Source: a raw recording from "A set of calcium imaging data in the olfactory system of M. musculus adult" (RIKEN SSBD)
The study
In vivo two-photon GCaMP imaging of the adult mouse olfactory system, from sensory neurons to mitral/tufted cells, comparing activity during nasal airflow (natural breathing, artificial sniffing or continuous flow) and during odors at several dilutions.

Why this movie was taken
It is one trial of a benzaldehyde/valeraldehyde series under periodic or continuous airflow. Here: benzaldehyde 1:100 with continuous airflow (both inferred from file labels; the odor itself may be pulsed). Mitral/tufted cells of the olfactory bulb are imaged, probably dendrites in glomeruli (inferred). GCaMP variant not recorded. Both panels show the same 509 x 24 µm strip, 0.66 µm per pixel. Top: gray fluorescence, fixed contrast, lightly smoothed. Bottom: dF/F against the mean of 47-52 s, 4 µm blur: black no change, red +30%, yellow +80%, white +150% or more, blue -25%, cyan -50%. 207 frames, 0.106 s apart, each the mean of 3 scans, cover 47.0-68.8 s of a 76 s recording. Odor onset is not recorded; about 54 s is inferred from other trials in the series. There is no motion or bleaching correction, so drift may mimic signal; the detector offset is not subtracted. The trial was not chosen for its content and may be uneventful.

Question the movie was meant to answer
Does mitral/tufted calcium signal change around the time of odor under continuous airflow, and if so where, when and in which direction?

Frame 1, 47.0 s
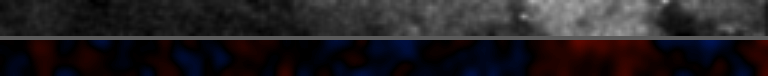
Mitral and tufted cells, the output neurons of the olfactory bulb, are at rest here before the inferred odor time. Each usually sends one apical dendrite into a single glomerulus, where axons of sensory neurons expressing the same odorant receptor release glutamate onto it. Depolarization and spiking let calcium into the dendritic tuft, and GCaMP reports that rise with a lag. Periglomerular and short-axon cells, along with granule cells deeper down, inhibit these neurons, so an odor can excite some glomerular outputs and suppress others. Sensory neurons also respond to the mechanical force of air, and continuous flow removes the usual sniff-locked rhythm; the trial asks what benzaldehyde adds to that steady drive.

The brightest patch of neuropil is about 85 µm across, the size of a mouse glomerulus, and is probably one tuft-filled glomerulus; the dark gap beside it may be a vessel or a border between glomeruli. Its high resting fluorescence could mean dense dendrites, strong expression or tonic calcium. That patch sits slightly above its own 47-52 s mean as a whole, consistent with a small spontaneous or airflow-driven fluctuation, though slow drift or bleaching could do the same. Elsewhere, weak rises and falls form a patchwork typical of noise, with no organized response.

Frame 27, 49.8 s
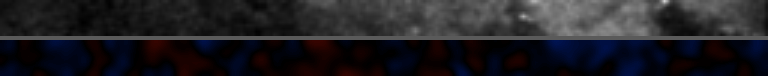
The mitral/tufted dendrites in the bright glomerulus swing repeatedly around their resting calcium signal, still before the inferred odor time. The whole tuft starts about 5% above its mean at 47.0 s, is about 6% below it at 47.5 s, jumps to about 11% above at 47.7 s for a single frame, then wavers, with shallow dips of 4-5% near 48.4 and 49.6 s and again weakly at 49.8 s. These rapid reversals rule out steady bleaching as the cause. The neuropil keeps its position against the dark gap beside it, so sideways drift is unlikely, but small focus shifts from brain pulsation remain possible.

If the change is neural, its spread across one glomerulus suggests fluctuating shared input: sister cells receive the same sensory axons and, from other work, are electrically coupled within the tuft. The shallow dips are close to frame-to-frame flicker, so they are not evidence of inhibition. Dimmer neuropil elsewhere shows only shifting, noise-like patches. These swings set the background an odor response must exceed.

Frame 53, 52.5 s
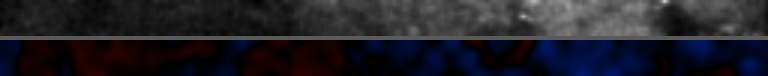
The mitral/tufted dendrites in the bright glomerulus stay about 6-8% above their mean for roughly half a second, from 49.9 to 50.4 s, the longest excursion so far, then fall to about 5% below it at 50.7 s and stay mostly low until 51.3 s. They return to near baseline by about 51.6-52.1 s, with a brief high at 52.2 s and another low at 52.5 s. No change is sustained before the inferred odor time. Excursions that outlast single frames and cover one whole tuft fit unsteady shared input to sister dendrites.

Tissue motion is a weaker rival. A small dark profile inside the tuft, perhaps a capillary or an unlabelled cell body, keeps nearly constant contrast while the tuft brightens and dims, and nearby landmarks hold their place. Small shifts in depth still cannot be excluded. Other territories average within a few percent of baseline throughout, so nothing here shows lateral inhibition from or onto this glomerulus.

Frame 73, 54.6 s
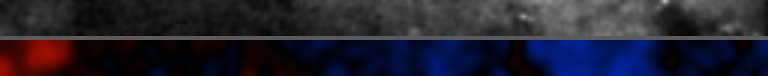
Mitral/tufted dendrites at the far end of the strip, away from the bright glomerulus, abruptly raise their calcium signal, making them the first good candidate for an odor response. They are at baseline at 54.3-54.5 s, but by 54.6 s a patch reaching about 45 µm in from the field edge is up by roughly 13% on average and nearly 20% at its peak, about fourteen times its own resting flicker, and brighter in raw fluorescence too. Its sharp inner boundary suggests part of one glomerulus, whose sensory axons may be driving the sister dendrites together. The time fits the inferred onset of about 54 s, but the rise still has to persist.

The bright glomerulus keeps reversing, weakly high at 52.8 and 53.9 s and about 8% low at 53.7 s, then falls at 54.6 s to its lowest yet, roughly 11% below its mean, with neighboring neuropil down a few percent. That could be early suppression through periglomerular or short-axon cells, or reduced tonic drive; given the earlier swings, a focus shift remains possible.

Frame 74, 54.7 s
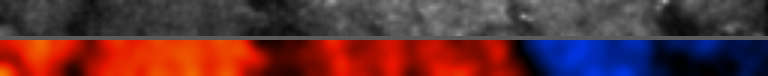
Mitral/tufted dendrites across much of the strip now switch on together, almost certainly the start of the odor response. The patch at the far end persists and climbs to about 32%, up to 45% in places, meeting the test set earlier. Within one frame, about 0.1 s, the neighboring territory of some 100-110 µm jumps from baseline to about 38%, and the neuropil between it and the bright glomerulus rises about 21%, both brighter in raw fluorescence. Weakly responding bands separate these territories, suggesting distinct glomeruli whose sensory axons differ in odor sensitivity; the edge patch's slight lead could reflect stronger or earlier input.

The bright glomerulus instead sinks to about 16% low, sharply bordered by excited tissue. Opposite signs across that border, with landmarks still in focus, make a common focus shift less likely and favor real suppression, probably through periglomerular or short-axon cells, which in other work give feedforward inhibition to projection neurons (PMC6565375), though reduced sensory drive would look alike. The neuropil beside it, slightly low at 54.6 s, has reversed, so its dip was not lasting inhibition.

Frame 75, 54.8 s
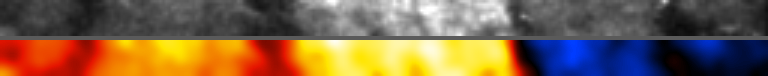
Mitral/tufted dendrites beside the suppressed glomerulus, which was brightest at rest, now give the strongest response in the strip. In 0.1 s their signal climbs from about 21% to roughly 90-105%, making them the brightest neuropil in raw fluorescence. Such a steep rise suggests a synchronous burst driven by sensory axons, probably amplified by coupling among sister cells. At about 145 µm wide, this territory may be more than one glomerulus.

The 110 µm territory climbs more slowly, from 38% to about 63%, while the edge patch is already leveling off near 35%. The first to respond is now the weakest of the three, so its lead probably reflects sensitivity or latency rather than the stronger input I suggested; one frame cannot show adaptation or inhibition.

The suppressed glomerulus holds about 16% below its mean, and neuropil beyond the dark gap is weakly low. Stray light from the excited neighbor would mask a dip, which strengthens the case for real suppression, through local inhibition or lost sensory drive.

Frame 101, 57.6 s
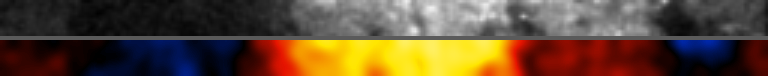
The odor response becomes rhythmic and sorts into glomerulus-specific time courses. The strongest territory fires five bursts, peaking near 55.1, 55.7, 56.3, 56.9 and 57.5 s, so about every 0.6 s. Peaks sink from about 140% to 84% and troughs from about 90% to 45%, so a slowly fading component lies under pulses of fairly steady size. That interval equals the artificial sniff cycle used elsewhere in this series, and no such rhythm preceded the odor. Pulsed odor carried by the steady airflow therefore explains it better than free-running breathing.

The edge patch also pulses every 0.6 s, about 0.3 s ahead of each burst, and it was first to respond at onset. The resting-bright glomerulus rebounds to about 33% by 55.2 s, then cycles almost with its neighbor, dipping 7-12% below its mean in later troughs, so its suppression recurs.

The 110 µm territory drops from about 63% to 13% by 55.3 s, crosses baseline near 56 s and ends about 4% low, without following the pulses; inhibition recruited by the first burst or sensory adaptation could do this. Beyond the dark gap, a small patch stays weakly low.

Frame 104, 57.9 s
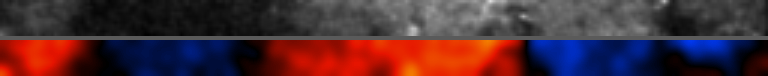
Mitral/tufted outputs move in opposite directions as the fifth odor-period burst fades. In the strongest territory, calcium falls from about 80% to 30% within 0.3 s. The part farther from the resting-bright glomerulus ends lower, about 25% against 37%, but both halves fall together, so they differ in level rather than in timing. The fall starts steeply and then slows, as expected if firing dropped abruptly and GCaMP then cleared quickly.

The resting-bright glomerulus swings from about 15% above to 12% below its mean, while the edge patch climbs from about 6% to 30% by 57.8 s and holds there. This is the same opposition seen in earlier cycles, so suppression recurs whenever the edge patch is active. A common odor pulse reaching glomeruli with different latencies, together with fast local inhibition, could produce it; the movie does not separate the two. Bright landmarks stay in place, so sideways motion is unlikely. The 110 µm territory stays about 5% low and the small patch beyond the dark gap remains weakly low.

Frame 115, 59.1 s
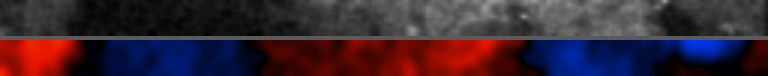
Mitral/tufted outputs keep to the same 0.6 s cycle, with glomeruli holding different phases. In the strongest territory the sixth and seventh bursts peak near 58.1 and 58.7 s at about 75% and 63%, falling to about 23% at 58.5 s and 15% at 59.1 s, so the rhythm is steady while its floor sinks. The resting-bright glomerulus rises with it, within about a frame, swinging from about 16-24% above its mean to 6-10% below. The edge patch runs nearly opposite, high near 58.4 and 59.0 s.

So even a train, begun with the odor response and matching the series' artificial sniff cycle, points to pulsed odor as the pacemaker. In other work mitral/tufted dendrites follow odor concentration as it fluctuates (PMC8127944), while awake mice breathe irregularly (PMC3610170). Sensory latency or local inhibition could set each glomerulus's phase. The 110 µm territory drifts from about 5% to 8% low without pulsing, and the patch beyond the dark gap stays low with only a weak ripple. This argues against shared motion and suggests lasting suppression, though slow drift remains possible.

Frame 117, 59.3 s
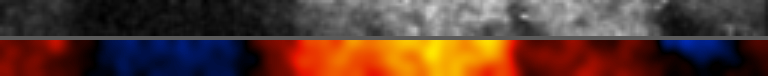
Mitral/tufted cells in the strongest territory fire their eighth burst, on schedule. Their calcium signal edges from about 10-20% at 59.1 s to 20-30% at 59.2 s, then jumps to roughly 45-60% at 59.3 s, with raw fluorescence brightening too. This comes 0.6 s after the last burst, so the drive is still regular, as expected from pulsed odor.

Both halves of the territory rise together; the half beside the resting-bright glomerulus only reaches a higher level. Shared timing is expected if one input drives both, so it does not by itself argue for two glomeruli. The resting-bright glomerulus rises at the same time, from about 10% below its mean through baseline to 14% above. The edge patch declines from about 26% to 14%, keeping its nearly opposite phase. The 110 µm territory stays about 7% low, outside this rhythm; the patch beyond the dark gap stays weakly low.

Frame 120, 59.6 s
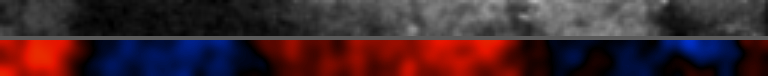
Mitral/tufted outputs complete the eighth burst as the edge patch begins its next one. The strongest territory holds near 45-60% at 59.4 s, then falls to about 15-20% by 59.6 s, a rate similar to earlier cycles, so firing probably stops early in each cycle and GCaMP clears before the next. The half beside the resting-bright glomerulus stays higher on the way down but keeps the same timing.

The resting-bright glomerulus reaches about 19% at 59.4 s, then slips to about its mean. Any lag behind its neighbor is a small fraction of a frame. The edge patch bottoms near 5% at 59.4 s and climbs to 27%, brightening in raw fluorescence too. Because this patch was first to respond at odor onset, its rise can be read as the leading edge of the next odor pulse rather than an aftermath of its neighbor's burst, though release from inhibition would look alike here. The 110 µm territory remains about 7% low without cycling.

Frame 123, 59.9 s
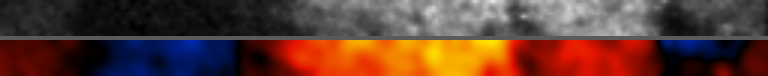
Mitral/tufted cells in the strongest territory fire their ninth burst while the edge patch falls, so the near-opposite phases persist. The strongest territory sinks to about 5-13% at 59.7 s, then climbs through 23-34% to 45-60% by 59.9 s, again 0.6 s after the last burst, in step with the presumed odor pulses. Its two halves rise together.

The resting-bright glomerulus turns from about 9% below its mean through baseline to 24% above, the same swing it has made in several cycles. The rise fills the whole tuft and raw fluorescence brightens, so light spilling from its neighbor is a poor explanation; shared odor-pulse timing is likelier. The edge patch slips from about 27% to 25% at 59.7 s, then drops to about 10% as the burst builds. It is already declining before its neighbor has risen, which allows inhibition from the neighbor but does not require it. The 110 µm territory stays about 8% low.

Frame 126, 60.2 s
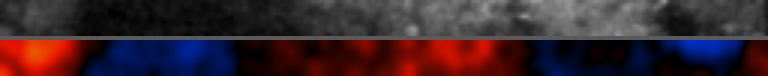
The ninth burst ends in the strongest territory as the edge patch rises again. Calcium in the strongest territory falls from about 45-60% to 37-54% at 60.0 s, then faster to 8-19% by 60.2 s; the half beside the resting-bright glomerulus again stays higher. That glomerulus keeps close to its neighbor's timing, dropping from about 24% above its mean to slightly below it.

The edge patch bottoms at about 5% at 60.0 s and climbs to about 30%, up to 40% at its core, with raw fluorescence brightening, 0.6 s after its last high. Its rise overlaps the neighboring burst's fading, which fits earlier-arriving drive from the next odor pulse, or release from inhibition.

The 110 µm territory stays about 7% low. The patch beyond the dark gap deepens slightly as the burst ends; it carries a ripple of one or two percent at the same rhythm, which could be weak modulation or stray light masking the dip during each burst.

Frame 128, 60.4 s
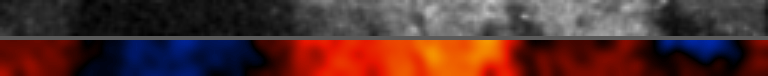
Mitral/tufted cells in the strongest territory start their tenth burst, again 0.6 s after the one before, so the presumed odor pulses continue. Their calcium drains to about 5-10% at 60.3 s, then jumps in one frame to roughly 30-45%, and raw fluorescence brightens. Both halves rise together, as in earlier cycles; the half beside the resting-bright glomerulus rises higher. That glomerulus joins in, from about 4% below its mean to 11% above.

The edge patch is already falling at 60.3 s, from about 30% to 23%, before the neighboring burst appears, and reaches about 14% at 60.4 s. This order weakens inhibition by that burst as what ends its firing; earlier arrival of the same odor pulse, or local feedback, fits better.

The 110 µm territory stays about 7% low. The patch beyond the dark gap is deeper before the burst and shallower during it, again compatible with weak modulation or stray light.

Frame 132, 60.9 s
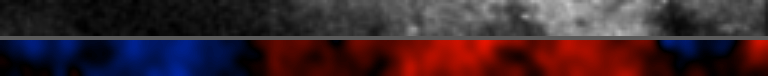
Mitral/tufted outputs end their pulsed response: the tenth burst fades and no new cycle begins. In the strongest territory calcium peaks at about 43-65% near 60.5 s, then falls steadily to about 7-20% by 60.9 s, highest in the half beside the resting-bright glomerulus.

The edge patch, due for its next rise about now, instead falls from about 8% through baseline to 4% low. Since this patch began each cycle ahead of the strongest territory, its silence is best read as a missing eleventh odor pulse. It also argues that the fading neighboring burst does not release it from inhibition.

The resting-bright glomerulus reaches about 29% and is still about 16% up at 60.9 s, later than it would usually have dipped. Its trough is missing together with the edge patch's burst, which suggests that its repeated dips were driven by the odor pulses. Neuropil at the opposite end of the strip rises briefly to about 20%. The 110 µm territory stays about 8% low.

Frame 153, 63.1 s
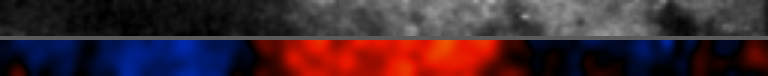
Mitral/tufted outputs settle into a different state: the pulses stop and the strongest territory rises to a moderate calcium plateau. Its signal bottoms near baseline, about 0-7%, at 61.1-61.2 s, recovers across both halves to about 15-25% by 61.6 s and creeps up to about 25-30% by 63.1 s. The 0.6 s rhythm is gone, not just hidden between sampled moments.

The edge patch stays 4-8% low for two seconds. Its silence, the lost rhythm and the roughly six-second length of the train fit the end of pulsed odor delivery better than adaptation or a pause in breathing. The resting-bright glomerulus falls to its mean by 61.1 s and hovers there or just below. Because the strongest territory first fell and then climbed again, its plateau is a delayed rise rather than a simple tail; lingering odor in the nose, sensory afterdischarge or persistent network activity could drive it.

The 110 µm territory steps to about 10% low, but the patch beyond the dark gap returns to baseline as the pulses end, so its low was tied to the odor period.

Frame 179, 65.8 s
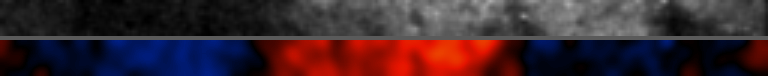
Mitral/tufted dendrites in the strongest territory hold their moderate calcium plateau, at roughly 16-30%, for the whole interval. Earlier bursts here lost more than half their signal within 0.3 s, so slow GCaMP clearance cannot explain a plateau lasting several seconds; these cells are probably still firing, driven by residual odor or persistent sensory or network activity. The half beside the resting-bright glomerulus stays higher, and the far half softens slightly near 64.9 s. Small fluctuations are shared by both halves, so they probably have common input.

The resting-bright glomerulus fluctuates as a unit again, about 11% low at 64.5 s, slightly above its mean at 64.9 s and weakly low afterward. This resembles its pre-odor swings, so it has probably returned to its resting, unsteady input rather than being inhibited by its still-active neighbor. The edge patch drifts back to about baseline without firing a burst. The 110 µm territory stays 9-10% low; it has been below its mean since about 56.5 s. Its signal was flat before the odor, so bleaching is unlikely; lasting suppression is favored, though a slow local focus drift is possible. Because detector offset is not removed, the true fall in this dim tissue is probably larger.

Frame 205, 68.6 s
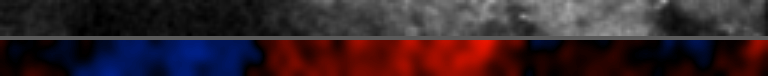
Mitral/tufted dendrites in the strongest territory lose their plateau unevenly but do not return to rest before the movie ends. Their signal drops from about 20-27% to 13-22% by 66.3 s, partly recovers at 66.5 s, sinks to 10-20% near 67 s, recovers once more near 67.9 s and is about 8-19% around 68.5 s, so the overall trend is down by two to three percentage points per second. Their firing has probably slowed rather than stopped, as residual odor clears, sensory axons adapt or network activity wanes. The half beside the resting-bright glomerulus stays higher.

The resting-bright glomerulus keeps reversing within its pre-odor range: about 7% low at 66.3 s, near its mean at 66.9 s, 9% low at 67.5 s, about 4% above at 67.9-68.0 s and 3% above at 68.6 s. The 110 µm territory remains 8-9% low without such swings, so lasting suppression or reduced sensory drive there remains probable, with local focus drift still possible. The edge patch stays near baseline, its response over.

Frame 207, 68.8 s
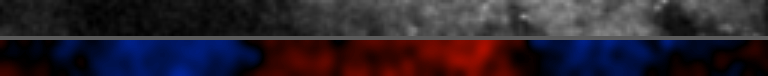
Mitral/tufted dendrites in the resting-bright glomerulus slip within 0.2 s from about 3% above their mean to 6% below it, first patchily and then across the whole tuft. The swing is no larger than its pre-odor fluctuations, so it probably reflects unsteady input or a small focus shift rather than renewed odor inhibition.

The strongest territory also dims slightly, to about 8-13%, still highest beside that glomerulus; this drop continues its slow, uneven decline and does not show that firing ended. The 110 µm territory stays about 8-9% low and the edge patch stays near baseline.

Overall, calcium rose near the inferred odor time in several territories, then diverged into ten regular bursts 0.6 s apart, a brief response followed by a prolonged low, and a fading plateau after the bursts stopped. Pulsed odor best explains the bursts. Excitation is clear; recurrent suppression of the resting-bright glomerulus is likely real, and lasting suppression of the 110 µm territory remains probable at best.

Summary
Sensory axons drive mitral/tufted dendrites within glomeruli, local interneurons can suppress them, and GCaMP reports the resulting calcium. From 47 to about 54.5 s, the dendrites showed only weak fluctuations, clearest in the glomerulus brightest at rest. An edge patch rose about 13% at 54.6 s. One frame later most of the strip followed, and by 54.8 s the strongest territory had reached about 100%, while the resting-bright glomerulus fell about 16% below its mean.

The response then ran as ten bursts at a steady 0.6 s interval. The strongest territory peaked at about 140% near 55.1 s and burst for the last time near 60.5 s; a slow component faded while each pulse stayed fairly large. The edge patch led each of these bursts by about 0.3 s and fell silent when the train ended. The resting-bright glomerulus cycled almost with its neighbor, rising and then dipping to or below its mean. The 110 µm territory fired once, returned to baseline by about 56 s, and sank to about 10% low by 61 s. After the train, the strongest territory dipped, then rose to a 20-30% plateau that weakened but outlasted the movie.

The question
Yes for timing, place and direction; partly for cause. Abrupt excitation appears at 54.6-54.8 s across three territories, with an opposite, sharply bordered fall in the resting-bright glomerulus. Between 55 and 60.6 s, activity follows a 0.6 s cycle that is absent before the odor; by 60.9 s the edge patch misses its next turn; at 68.8 s weak excitation and the low remain. A repeat trial with the same odor shows the same ten bursts, edge-patch lead, early dip and late plateau, so these are not accidents of one recording. The 110 µm territory is less reproducible: in the repeat it decayed over about three seconds and its low was shallower. The interval equals the artificial sniff cycle of the periodic-airflow trials, so pulsed odor in steady airflow is the likely pacemaker. Odor and airflow were not recorded, and no air-only control was examined.

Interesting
First, the edge patch and strongest territory alternated in a near-opposite phase. The edge patch was first at onset, fell before its neighbor rose, and did not fire after the tenth burst, so each odor pulse probably reached it earlier; release from inhibition is less likely. Confidence in the order is high, in its cause moderate. Recording odor at the nose and imaging sensory axons simultaneously would test this.

Second, the resting-bright glomerulus dipped as the edge patch first rose and again in most later cycles, and stopped dipping when the pulses ended. Feedforward inhibition through periglomerular and short-axon cells is known from other work (PMC6565375) and could do this, but so could phasic loss of sensory drive. Confidence in the dips is fairly high. Local GABA-receptor block would separate the causes.

Third, the 110 µm territory gave one brief response and then stayed low, and the strongest territory gained a plateau only after the bursts stopped. In valeraldehyde trials the same territory instead fell below its baseline after odor, so the plateau is probably specific to benzaldehyde, through lingering odor, sensory afterdischarge or persistent network activity. Confidence is high that the plateau occurs and low about its source; confidence in the lasting low is moderate. More repeats, an air-only control and a calcium-independent reference fluorophore would help.

